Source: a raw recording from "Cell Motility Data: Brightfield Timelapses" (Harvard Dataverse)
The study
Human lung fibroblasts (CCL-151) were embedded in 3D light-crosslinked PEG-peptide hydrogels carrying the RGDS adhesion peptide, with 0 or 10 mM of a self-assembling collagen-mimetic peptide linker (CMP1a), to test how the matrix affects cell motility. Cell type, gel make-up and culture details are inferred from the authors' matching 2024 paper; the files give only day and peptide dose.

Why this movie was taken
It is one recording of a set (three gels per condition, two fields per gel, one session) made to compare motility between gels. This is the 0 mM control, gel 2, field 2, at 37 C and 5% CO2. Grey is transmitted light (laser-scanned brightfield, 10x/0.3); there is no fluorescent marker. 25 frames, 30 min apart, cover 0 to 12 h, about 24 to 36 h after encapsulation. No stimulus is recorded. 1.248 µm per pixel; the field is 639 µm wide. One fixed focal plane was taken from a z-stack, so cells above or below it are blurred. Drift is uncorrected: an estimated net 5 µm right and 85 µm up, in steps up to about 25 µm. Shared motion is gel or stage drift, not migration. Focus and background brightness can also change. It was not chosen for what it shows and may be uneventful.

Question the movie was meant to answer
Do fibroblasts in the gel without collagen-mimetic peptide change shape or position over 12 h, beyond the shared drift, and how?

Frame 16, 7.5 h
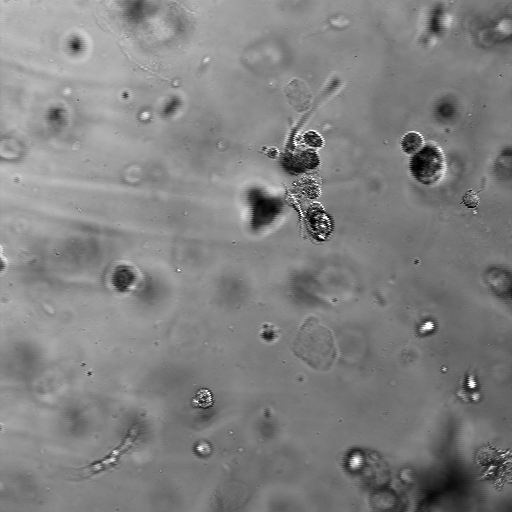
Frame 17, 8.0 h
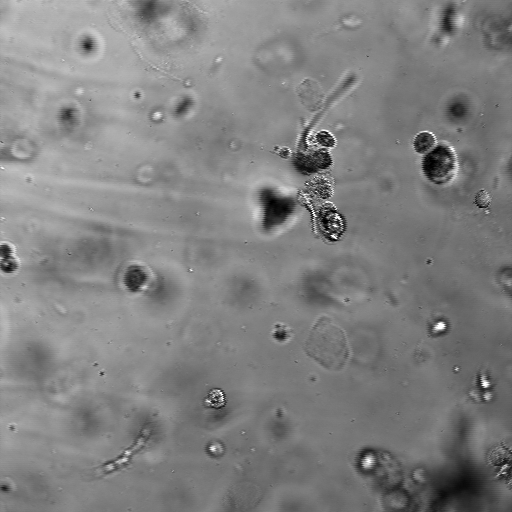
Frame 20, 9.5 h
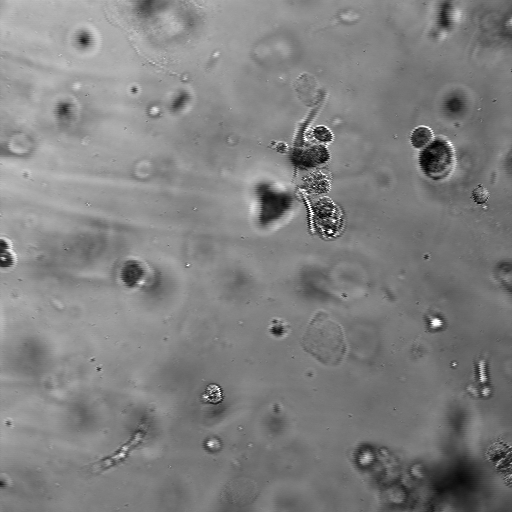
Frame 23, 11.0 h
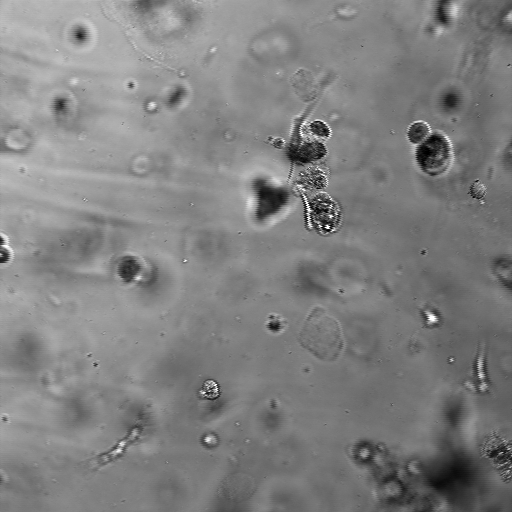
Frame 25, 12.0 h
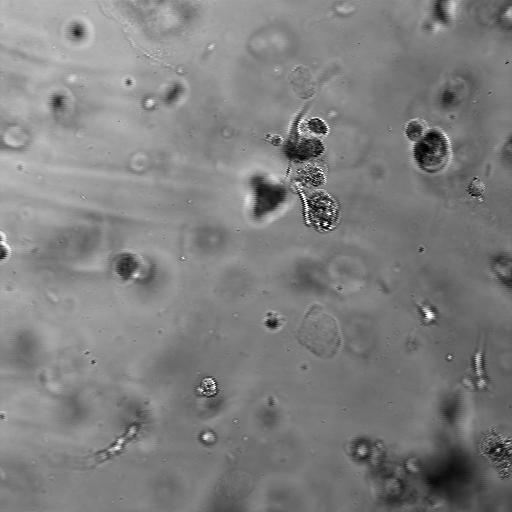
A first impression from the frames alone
Long leading process collapses within one interval, then regrows along much the same course. Seen: the process is about 115 µm with a dark, thick tip at 8.5 h, about 70 µm without that tip at 9.0 h, and back to about 115 µm by 12.0 h, again passing the pale oval. It shortens at least four times faster than it grew, while neighbouring cells stay equally sharp. Known: protrusions retract when tip adhesions fail under actomyosin tension, and movement in fine-mesh PEG gels generally needs proteolysis. Inference: the tip lost its grip on RGDS and the cell then reused a track it had already opened or softened. However, regrowth (about 8 µm per half hour) was no faster than the first growth (about 10 µm), so an open channel is not proven.

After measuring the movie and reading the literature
Cell arm collapses, then regrows beside old course
One lung fibroblast in a synthetic gel lost nearly half of a 120-micrometre arm within 30 minutes, then over three hours regrew about three quarters of the loss along a course that, in this flat view, forked away from the old one.

What cannot be tested comes first. The movie is one focal plane every 30 minutes with no marker of adhesion, force or matrix, so neither the cause of the collapse nor the three-dimensional path of regrowth can be established. The claim concerns one cell and one event.

That cell extended an arm over several hours, then lost nearly half of it in one interval. After drift correction the tip lay 122 µm along its path at 8.5 h and 67 µm at 9.0 h, about six times the mean growth rate and about 3.5 times the fastest growth step. Neighbours stayed equally sharp and the emptied region returned to nearly its earlier brightness, leaving a rounded stump. A distal piece tilted far out of focus is unlikely but not excluded.

The arm then regained about three quarters of the loss, reaching about 107 µm at 12 h. The first reader thought it retraced its course. In the image plane it did not: the base kept its line in 3 of 3 rows, and the new arm lay to the left of the old one in all 6 rows beyond the stump, by 5-7 µm along much of its length against about 1 µm of wander in first growth. Two measurements go the other way: the end converged towards the old axis at 12 h, and was so blurred that its position there is weak. Projection could hide a shared stretch or exaggerate a small change of depth. Regrowth was not faster than first growth, so reuse of an opened channel has no positive support here, though a channel that moved is possible.

Loss of tip grip remains an inference. Marks in the gel moved 0.17-0.27 µm at the collapse, about 2 SD of other intervals, but distant cells moved as much, and the oval was itself a registration landmark. The recoil test is inconclusive.

Elsewhere, one of five other movies, a 10 mM gel, shows a larger collapse of about 109 µm with partial regrowth close to the old line. So forking is 1 of 2 events, and counts against a general rule. No equivalent was noticed in selected frames of three 0 mM movies, too few to compare conditions.

Continuous extension and retraction of fibroblast protrusions in 3D collagen is already described (PMC2764386). The record does not mention this event, and the matching paper was not available. This is an ordinary protrusion cycle, clearly measured. The only addition is that one regrown arm took a neighbouring course.

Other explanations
(1) Reuse of an opened or softened channel: about 10%. For: convergence near the tip at 12 h; near-return to the old line in the second movie; a channel could shift sideways after release. Against: displacement of about one process width in all 6 rows beyond the stump; regrowth no faster than first growth. (2) Distal part left the focal plane while attached: about 7%. For: single plane, the tip was already blurred, the regrown end is blurred. Against: distal zone near empty level, rounded stump, sharp neighbours. (3) Distal piece severed: about 3%; no fragment seen in plane. (4) Regrowth by another branch or overlapping cell at another depth: about 4%; the base looks continuous. (5) Registration or frame artefact: about 1%.

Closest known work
Nearest: PMC2764386 (passages opened): ocular fibroblasts in 3D collagen extend and retract protrusions, existing ones continuously retracted while new ones form, migration rare. Same: on-the-spot protrusion cycling. Different: fibrillar collagen, area index; old and new paths not compared in the passages read. PMC3857815 (passages opened): dermal fibroblasts in MMP-degradable RGD-PEG, multipolar, vinculin at protrusion tips; same matrix class, no collapse-and-regrowth path in the passages read. PMC6946139 (passages opened): endothelial protrusions in hydrogel retract with measurable matrix displacement; different cell, and a model for the force test. PMC4623072, PMC7374753 (abstracts only): related 3D fibroblast protrusion and myosin work. Left as new: only the single measured fork between the old and new course in a PEG-peptide gel. Two last searches on path reuse were refused, so this gap is not proof of novelty.

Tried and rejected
Windows beside the tip gave 6-8 µm apparent gel jumps; rejected because the tip's halo filled them. Threshold tip trackers failed before 6 h, at gaps (8.5 h), and after 10.5 h; strips and images were used to decide which values to keep. Mean darkness of the base rose from 6.5 to 9.0 h, before as well as across the collapse, then fell; no transfer of material is claimed. Ridge positions in the second movie were confused by crossing processes.

